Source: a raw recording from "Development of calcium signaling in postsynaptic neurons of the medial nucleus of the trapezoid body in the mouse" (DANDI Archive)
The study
The medial nucleus of the trapezoid body (MNTB) is an auditory brainstem relay of glycinergic neurons, each driven by a giant glutamatergic synapse, the calyx of Held. The authors imaged calcium in brainstem slices from mice aged one day to three weeks, spanning hearing onset at about day 12, while giving transmitter receptor agonists or trains of electrical stimuli.

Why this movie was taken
It is one recording of many, made to compare receptors and ages; here DHPG, an agonist of group I metabotropic glutamate receptors, is applied to a slice from a postnatal day 21 mouse (sex not recorded). Widefield fluorescence of GCaMP, brighter as calcium rises. Left: fluorescence with fixed contrast, not corrected for bleaching. Right: dF/F against the first 40 s, with a rough linear bleaching correction using the last 40 s; dark grey is no change, black -3.2%, white +9.7%. Paired light and dark edges may be tissue movement, slowly darkening cells bleaching, and bands or uniform shifts optical. It runs 0 to 594.9 s in 100 frames, about 6 s apart (every second raw frame, pixels binned 4x4). Motion is not corrected. Drug timing, dose and spatial scale are not recorded; orientation may be rotated or mirrored.

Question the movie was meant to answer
Does calcium in MNTB neurons of this age change during a recording with DHPG, and if so when and in which cells?

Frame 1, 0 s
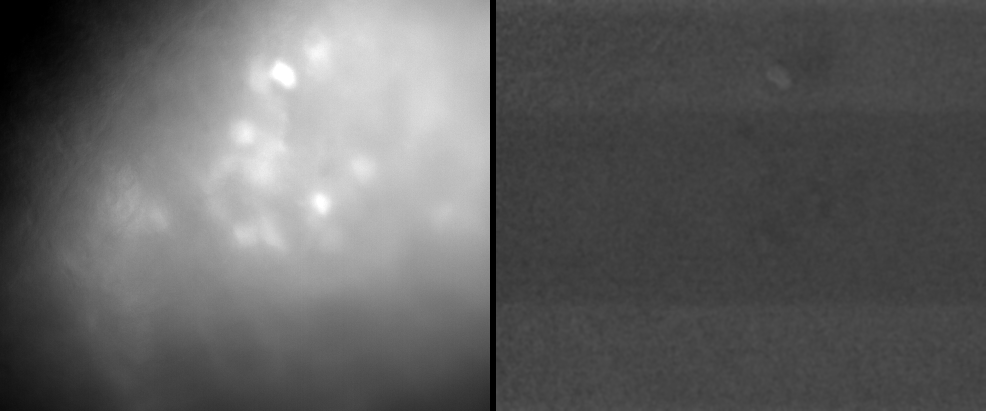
The MNTB principal neurons here rest at a steady calcium level, with no sign yet of a coordinated rise. Roughly a dozen GCaMP-filled cell bodies, some sharp and others blurred because they lie deeper, cluster in a hazy glow that probably mixes neuropil and out-of-focus cells. Each such neuron is normally driven by one calyx of Held, whose glutamate opens AMPA and NMDA receptors; the neuron spikes, calcium enters through voltage-gated channels, and pumps and exchangers clear it. Its own output is glycinergic inhibition of other auditory nuclei.

DHPG bypasses the ionotropic receptors. In other neurons, mGluR1 and mGluR5 couple through Gq to phospholipase C and IP3, releasing calcium from the endoplasmic reticulum, and can also depolarise the cell through cation channels. At day 21, well after hearing onset, the question is whether that pathway still has enough strength to raise somatic calcium.

The dF/F map is nearly flat apart from optical banding. The brightest soma sits only faintly above its baseline average, which could be a small calcium fluctuation, early bleaching or slight movement. Its strong raw brightness may reflect high GCaMP expression, raised resting calcium or poor health; one frame cannot separate these.

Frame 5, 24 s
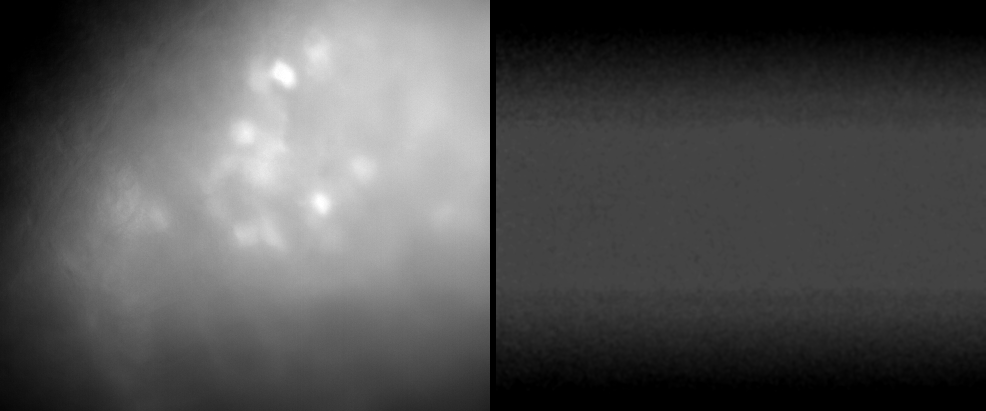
The MNTB neurons stay at their resting calcium level over these 24 s. No soma in the central cluster rises above its surroundings in dF/F up to 18 s, and the raw image keeps the same cells at much the same relative brightness. The centre of the map at 24 s is unusually smooth, probably because that frame largely sets its own reference there, so it adds little evidence by itself. The broad dark bands run straight across cells and cell-free tissue alike, so they are illumination or camera effects rather than calcium falling; they could still hide a small change in the uppermost cells.

The faint excess in the brightest soma fades step by step, from about 0.6% to 0.1% over its surroundings by 24 s. Because the reference comes from the first 40 s, a slow decline should run down through zero within that window. That favours bleaching or gradual drift over a brief calcium transient, though slow calcium clearance remains possible. The weak dark patches near other somata also fade, probably for similar reasons.

With no synchronous firing or store release visible, this serves as a quiet baseline, although whether DHPG has reached the slice is unknown.

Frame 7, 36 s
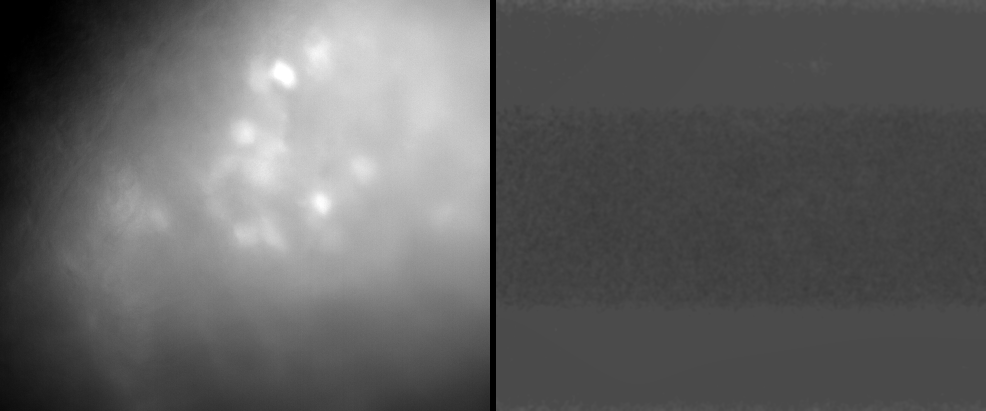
The MNTB neurons remain at rest, and the baseline window closes without a coordinated calcium rise. The central somata keep the same relative brightness and none stands out from the surrounding tissue in dF/F. The shifting bands cross cells and background together, so they do not report calcium.

The band that had covered the uppermost neurons has lifted at 36 s, and the brightest soma sits level with its surroundings. That is weak evidence of quiet in these cells, because the map there is almost noise-free, as if this frame largely sets its own reference. A very faint speck of excess appears at the lower edge of the brightest soma's neighbour, the blurred cell beside it. It is close to the noise, so it could be a slight focus shift or camera noise as easily as a small local calcium rise, and would count as a response only if it grows or persists.

Nothing yet suggests mGluR-driven store release or sustained spiking. With drug timing unknown, this quiet says nothing about whether the neurons can respond to DHPG.

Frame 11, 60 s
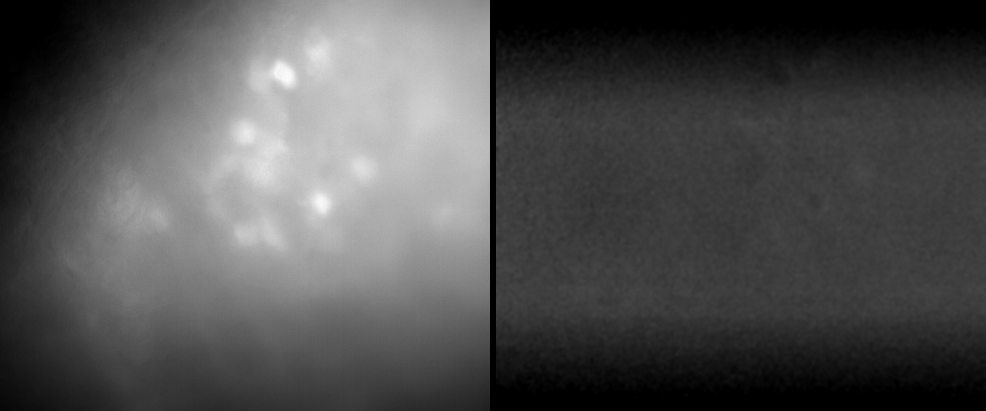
The MNTB neurons still show no calcium rise; the two brightest somata instead slip slightly below baseline. The brightest soma becomes a faint dark patch in dF/F by 48 s and stays darker than its surroundings through 60 s, and the bright soma lower in the cluster does the same more weakly. This continues the first cell's earlier decline, so bleaching beyond the rough linear correction is the likeliest cause, with focus drift or slow calcium clearance also possible.

The speck beside the brightest soma's neighbour was not confined to one frame, as I had said: traces remain at 48 and 54 s. It does not grow, though, and similarly faint light edges flank other somata, which suits a tiny tissue shift better than local store release.

The deep darkening at the field edges at 60 s crosses cell-free tissue, so it is optical, and it could mask small changes in the uppermost neurons. No mGluR response is evident yet, whether or not DHPG has arrived.

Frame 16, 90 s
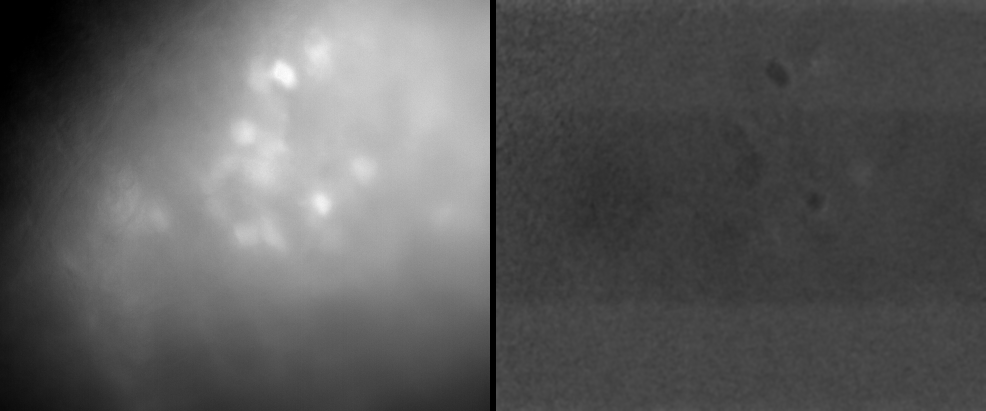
The MNTB neurons still show no coordinated calcium rise, and the two brightest somata keep sinking below baseline. Their dF/F patches darken gradually from 60 to 90 s, while weaker darkening appears in the central cluster and over the hazy tissue to one side of it. Decline over many frames in the brightest cells fits bleaching faster than the linear correction allows; a real fall in resting calcium is possible but cannot be separated from it.

One blurred soma at the cluster's outer side does the opposite, staying faintly above its surroundings throughout. This patch lies over the cell body, so my earlier description of only light edges was incomplete. It could be a small calcium rise, but slow focus drift, dimming sharp cells and favouring a deeper one, would also explain it, as would weaker bleaching. It shows no abrupt onset, so it is poor evidence for mGluR-driven store release.

The bands clear from the uppermost neurons by 90 s, revealing no hidden response there.

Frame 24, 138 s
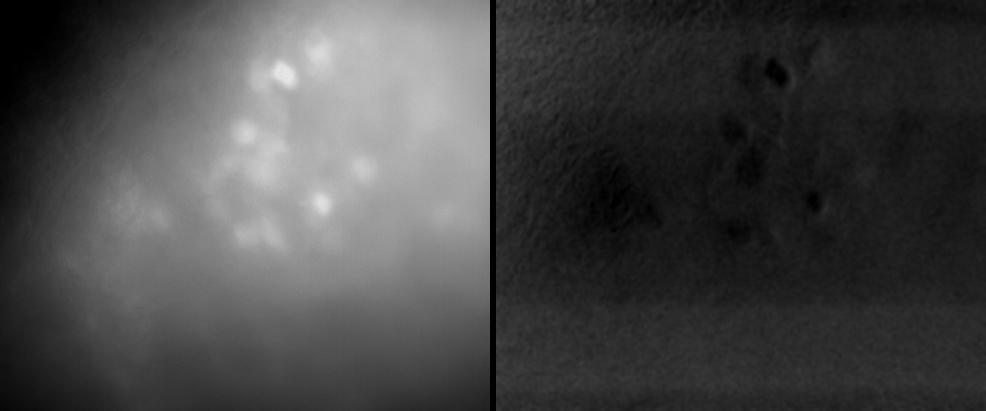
The MNTB neurons show no calcium rise; instead, more of them fall below baseline. The two brightest somata keep darkening in dF/F, and from about 114 s, more clearly at 132 to 138 s, the central cluster and the lower pair of somata darken too. The hazy tissue to one side of the cluster also deepens into a distinct patch.

Movement now explains part of this. Light crescents appear along the same side of both brightest somata from 114 s, and relief-like texture sharpens in cell-poor tissue, as expected if the slice shifts slightly. Focus drift and bleaching could add the darkening over whole cell bodies. Lower resting calcium cannot be excluded, but the whole field also dims by about 1.7% between 126 and 138 s, cell-free areas included, so a shared optical change is likely.

The outer blurred soma stays faintly raised until 132 s, then nearly merges with its surroundings, weakening the case for a sustained response. A dip at nearly the same time occurs in an NMDA recording from the same animal, so it is not specific to DHPG. A solution exchange near two minutes, disturbing the bath and the slice, would explain both, but no drug timing confirms it.

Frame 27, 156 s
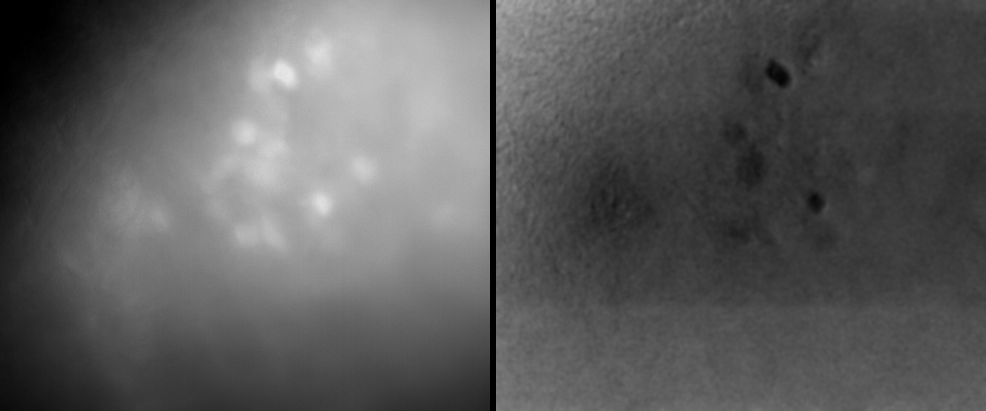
The MNTB neurons still show no calcium rise of their own. dF/F climbs from 138 to 156 s, but across the whole field, most strongly in the dim, cell-poor corner and along the dim lower margin, while the somata remain dark against it. An mGluR response should be strongest in GCaMP-filled cells or their neuropil. A gain that is largest where fluorescence is weakest instead suggests a little extra background light, which is a bigger fraction of a dim signal; returning illumination could add to it. The recovery also supports reading the earlier field-wide dimming as optical.

The two brightest somata stay well below their surroundings, consistent with bleaching plus slight movement or focus drift. The uppermost neuron beside the brightest one now shows paired dark and light edges, which fits displacement. The outer blurred soma is again faintly lighter than its surroundings, but only about as much as before, so it remains weak evidence for a response.

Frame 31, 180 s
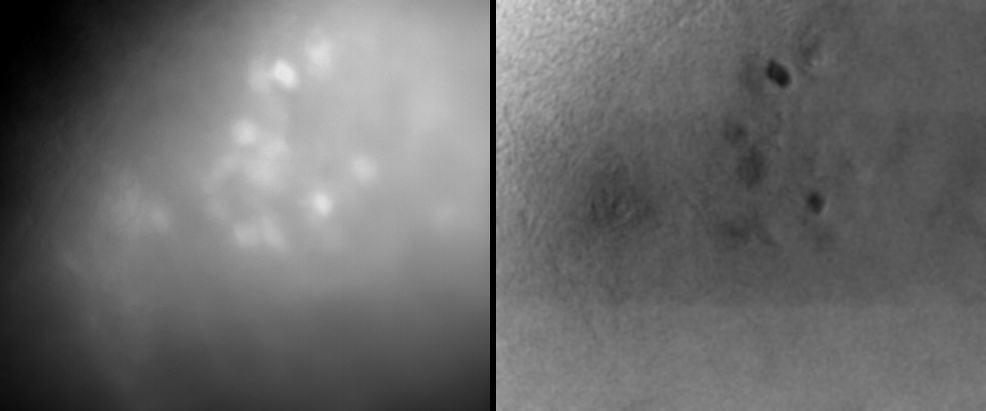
The MNTB neurons still show no calcium response of their own; between 156 and 180 s they rise in dF/F only together with the tissue around them, by about 1.4% across the field. The two brightest somata, the central cluster and the lower pair all remain darker than their surroundings, with little change in contrast. A slow neuropil response to DHPG could also look diffuse, but it should favour the GCaMP-rich haze. Instead, the gain stays largest in the dim, cell-poor corner, and the hazy patch beside the cluster remains relatively dark, which again suits added background light.

The relief-like texture in that patch and the paired edges at the uppermost neuron hold their form, so the tissue has probably settled in a slightly shifted position or focus. The outer blurred soma now almost merges with its surroundings, further weakening the case for a sustained mGluR response. Small, slow calcium changes could still be hidden beneath bleaching and drift.

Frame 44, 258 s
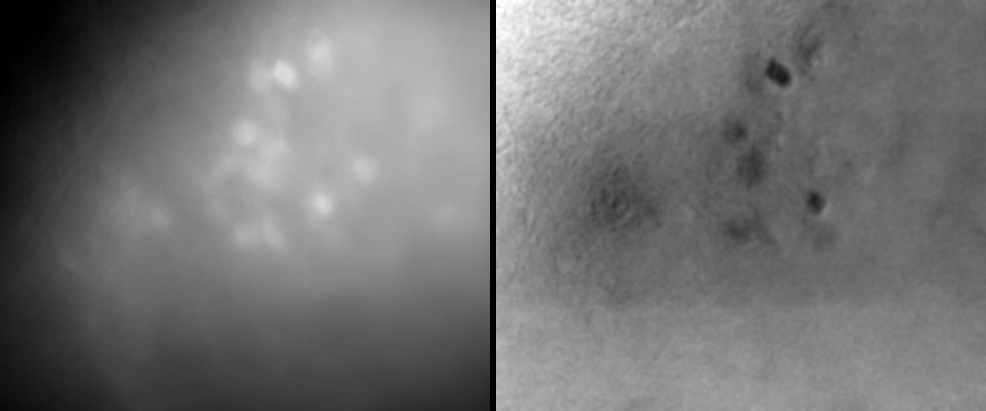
The MNTB neurons still give no calcium response of their own between 180 and 258 s. The two brightest somata remain well below baseline without a transient, and the central cluster and lower pair stay darker than the tissue around them. Group I mGluR store release in other neurons usually appears as a discrete rise or oscillations over seconds to tens of seconds; no soma shows either.

dF/F instead creeps up across the field, still most strongly in the dim, cell-poor corner, while raw fluorescence over the cell-rich tissue falls slightly. The rise is therefore probably added background light or the bleaching correction rather than calcium. Early bleaching that slows later would also leave bright somata below a straight-line correction, as here.

The hazy patch stands out more darkly and the uppermost neuron's paired edges sharpen slightly, so the tissue is probably still drifting a little rather than fully settled, as I had suggested. The outer blurred soma no longer stands out, which argues further against a sustained response there.

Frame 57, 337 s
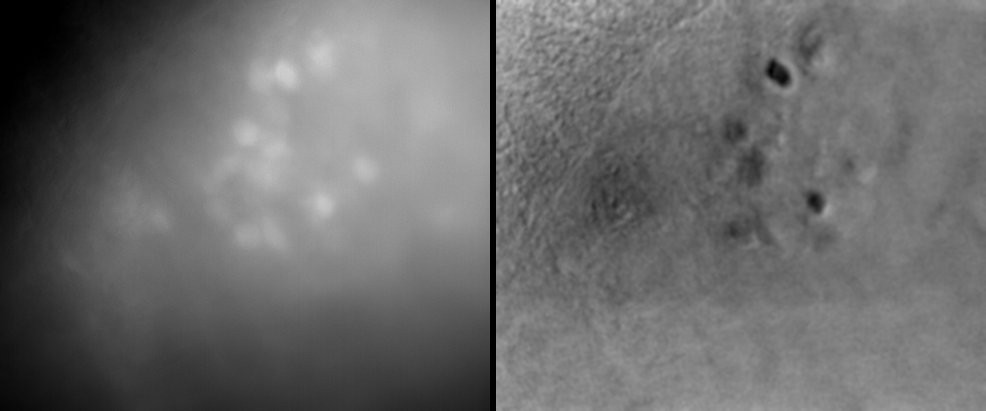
The MNTB neurons still show no calcium rise of their own. The slice instead shifts slightly between 300 and 312 s and does not return by 337 s. Light edges strengthen along the same side of the brightest somata, and the outer blurred soma, which had merged with its surroundings, splits into a dark side and a light side. Relief texture sharpens across the cell-poor tissue at the same time. Such a shared, one-way displacement is mechanical; GCaMP reporting store release should brighten whole somata. A solution change or pressure in the bath could have moved the tissue, but that is a guess.

The excess in the dim corner drops with the shift, and the lower margin loses some too, which supports reading the earlier rise there as background light. The GCaMP-rich haze on the far side of the cluster lightens slightly, but broadly and without any soma standing out. Small optical changes explain this more easily than a neuropil response, though a weak one cannot be excluded.

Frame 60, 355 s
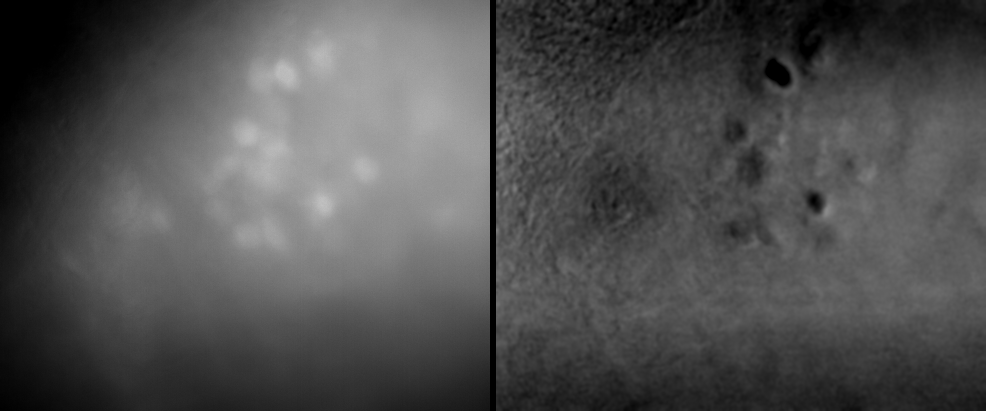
The MNTB neurons still show no calcium rise, and the darkening that dominates this interval is not a fall in their calcium. dF/F slips slightly across the field by 349 s. At 355 s it drops abruptly along the upper and lower edges, in straight bands that cross somata, hazy tissue and cell-poor tissue alike, much like the edge darkening at 60 s. Calcium clearance would follow cell bodies or neuropil, so a change in illumination or camera readout is far likelier.

The brightest soma and the uppermost neuron look darker at 355 s mainly because the upper band lies over them, and a small response there could be hidden. Outside the bands, the central cluster, the lower pair and the hazy patch keep about the same contrast with their surroundings. The outer blurred soma also keeps its paired dark and light sides, so the slice has probably stayed in its shifted position. No soma shows a discrete rise or oscillation suggesting mGluR-driven store release.

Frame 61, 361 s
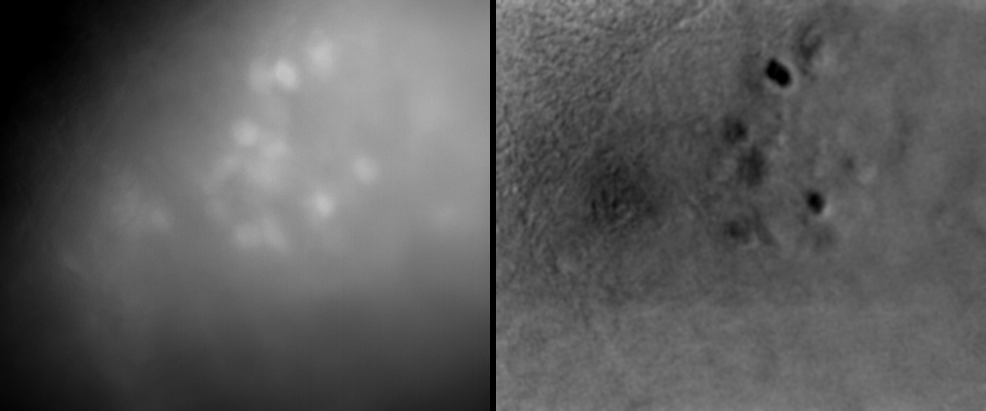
The MNTB neurons still show no clear calcium rise at 361 s, and the edge darkening of 355 s has reversed within a single frame, about 6 s. The upper and lower margins brighten in dF/F while a broad middle band, with a straight lower boundary, darkens slightly across somata, haze and cell-poor tissue together. Calcium would not swap between bands like this, so the pattern supports an illumination or camera origin.

One blurred soma on the outer side of the central cluster is now faintly lighter than the adjoining tissue, having crept up by about 0.4% since just before the slice shifted. It could be the start of a calcium rise, but part of the gain came with the shift, so it is not yet a response.

With the upper band gone, the brightest soma and the uppermost neuron look as they did before it arrived: the first is still far below baseline with a light edge on one side, the second has paired dark and light edges. No lasting response was therefore hidden there, though a brief one could have been missed. The lower pair and the lower bright soma keep their contrast with nearby tissue. The hazy patch looks broader and darker, probably because the middle band lies over it rather than because its calcium fell.

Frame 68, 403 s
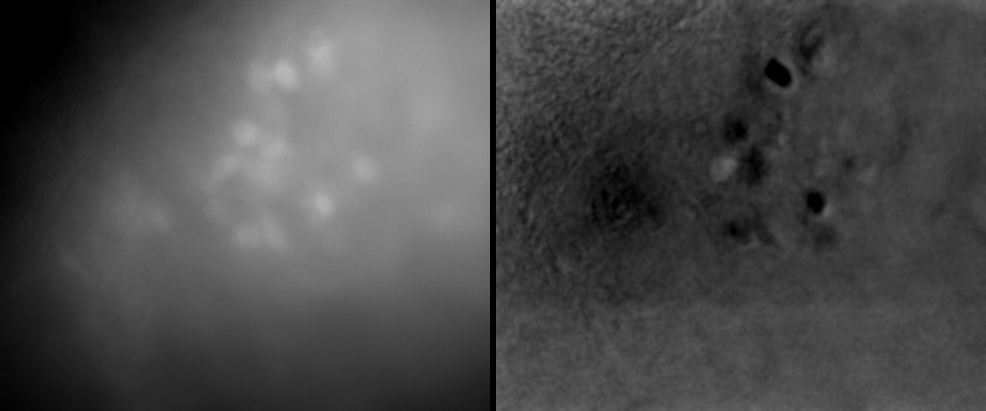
One MNTB neuron now shows the first convincing candidate calcium rise. A soma on the outer side of the central cluster, barely lighter than its surroundings at 361 s, speeds up from about 373 s, climbs most steeply between 379 and 397 s, and is about 2% above its starting level relative to local tissue at 403 s; its cell body also becomes more distinct in the raw image. The gain fills the soma while dF/F falls across the surrounding field. The slice barely moves during the climb and other cells' paired edges hardly change, so a shared shift or added light explains it poorly.

A climb over about 30 s would suit slow mGluR-driven store release or depolarisation with calcium entry, although DHPG raises somatic calcium rapidly in dissociated hippocampal neurons (PMC3197673). Spontaneous activity or failing calcium control in one unhealthy cell could look the same, and the unknown drug timing leaves these open. A local focus change is less likely.

The other resolved somata do not join in. The field-wide darkening, which includes cell-poor tissue, is probably optical or bleaching-related rather than falling calcium.

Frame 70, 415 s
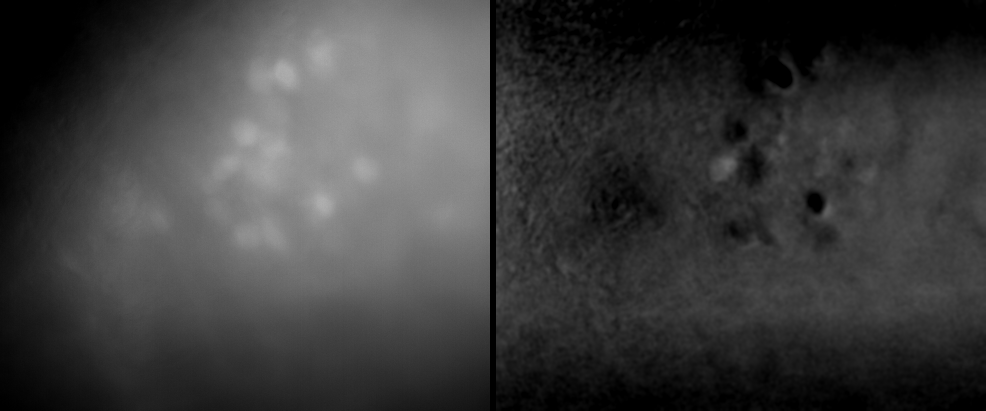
The responding MNTB neuron holds its calcium gain from 403 to 415 s, and even adds a little to it, rather than returning to rest. Its soma, on the outer side of the central cluster, remains clearly lighter than its surroundings in dF/F in every frame, with its lead over local tissue growing from about 2.0 to 2.3%; the slight dimming at 415 s is shared with nearby tissue, so it need not mean clearance. The elevation has lasted tens of seconds, too long for a single spike's calcium transient. It would suit continuing store release or calcium entry that nearly balances extrusion. In cortical neurons DHPG produces such a sustained phase through store-operated entry, but after a rapid first peak (PMC5735122) that this cell lacked. Spontaneous firing, poor calcium control or a lasting local focus change could also give a plateau.

No other resolved soma joins in: the rest of the cluster, the lower pair and the lower bright soma stay dark. The straight edge bands return, beginning at 409 s and deepening by 415 s, across cells and cell-poor tissue alike. They are optical, as at 355 s, and could mask a small response in the uppermost neurons.

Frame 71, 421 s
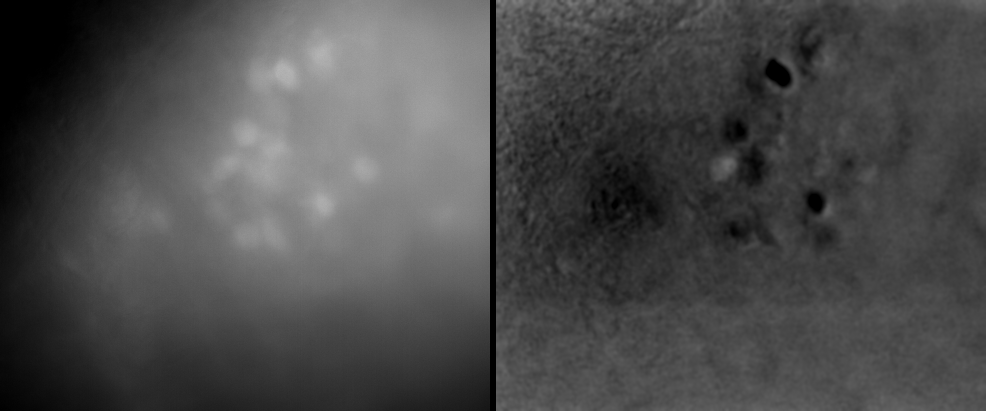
The responding MNTB neuron still holds its calcium above rest at 421 s, nearly 50 s after its climb gathered speed. Its soma stays clearly lighter than the adjoining cells in dF/F even as the optical banding across it changes, so the banding cannot be producing the gain. With no clear further rise or decay, calcium entry or store release probably now balances extrusion, although a lasting focus change in this one cell would also look steady.

The uppermost neurons are readable again because the edge bands have cleared within about 6 s, in the same straight-edged swap seen at 361 s. The brightest soma is still far below baseline, and its upper neighbour keeps its mixed dark and light edges, so no lasting response was hidden there. The rest of the central cluster, the lower pair and the lower bright soma also stay dark. A single responder is weak evidence for a general group I mGluR response at this age.

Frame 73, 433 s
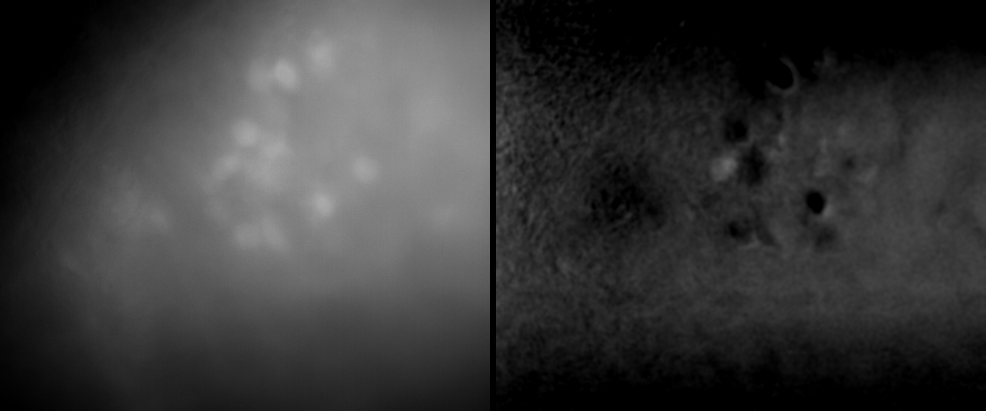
The responding MNTB neuron keeps its calcium raised through 433 s, about a minute after its climb gathered speed. Its soma stays clearly lighter than its neighbours at 427 s and again at 433 s. The slight drop in its own dF/F at 433 s is matched by the tissue around it, so it gives no evidence of clearance. A plateau this long without visible oscillation would suit calcium entry or store release balanced against extrusion, whether driven by mGluRs or by failing calcium control in this one cell; a lasting local focus change remains possible.

No second neuron joins in. The rest of the central cluster, the lower pair and the lower bright soma keep their contrast with nearby tissue. At 433 s the upper and lower edges darken abruptly again, across cells and cell-poor tissue alike. This optical band leaves little of the brightest soma beyond its light rim and hides most of its upper neighbour, so a response in those two cannot be judged now.

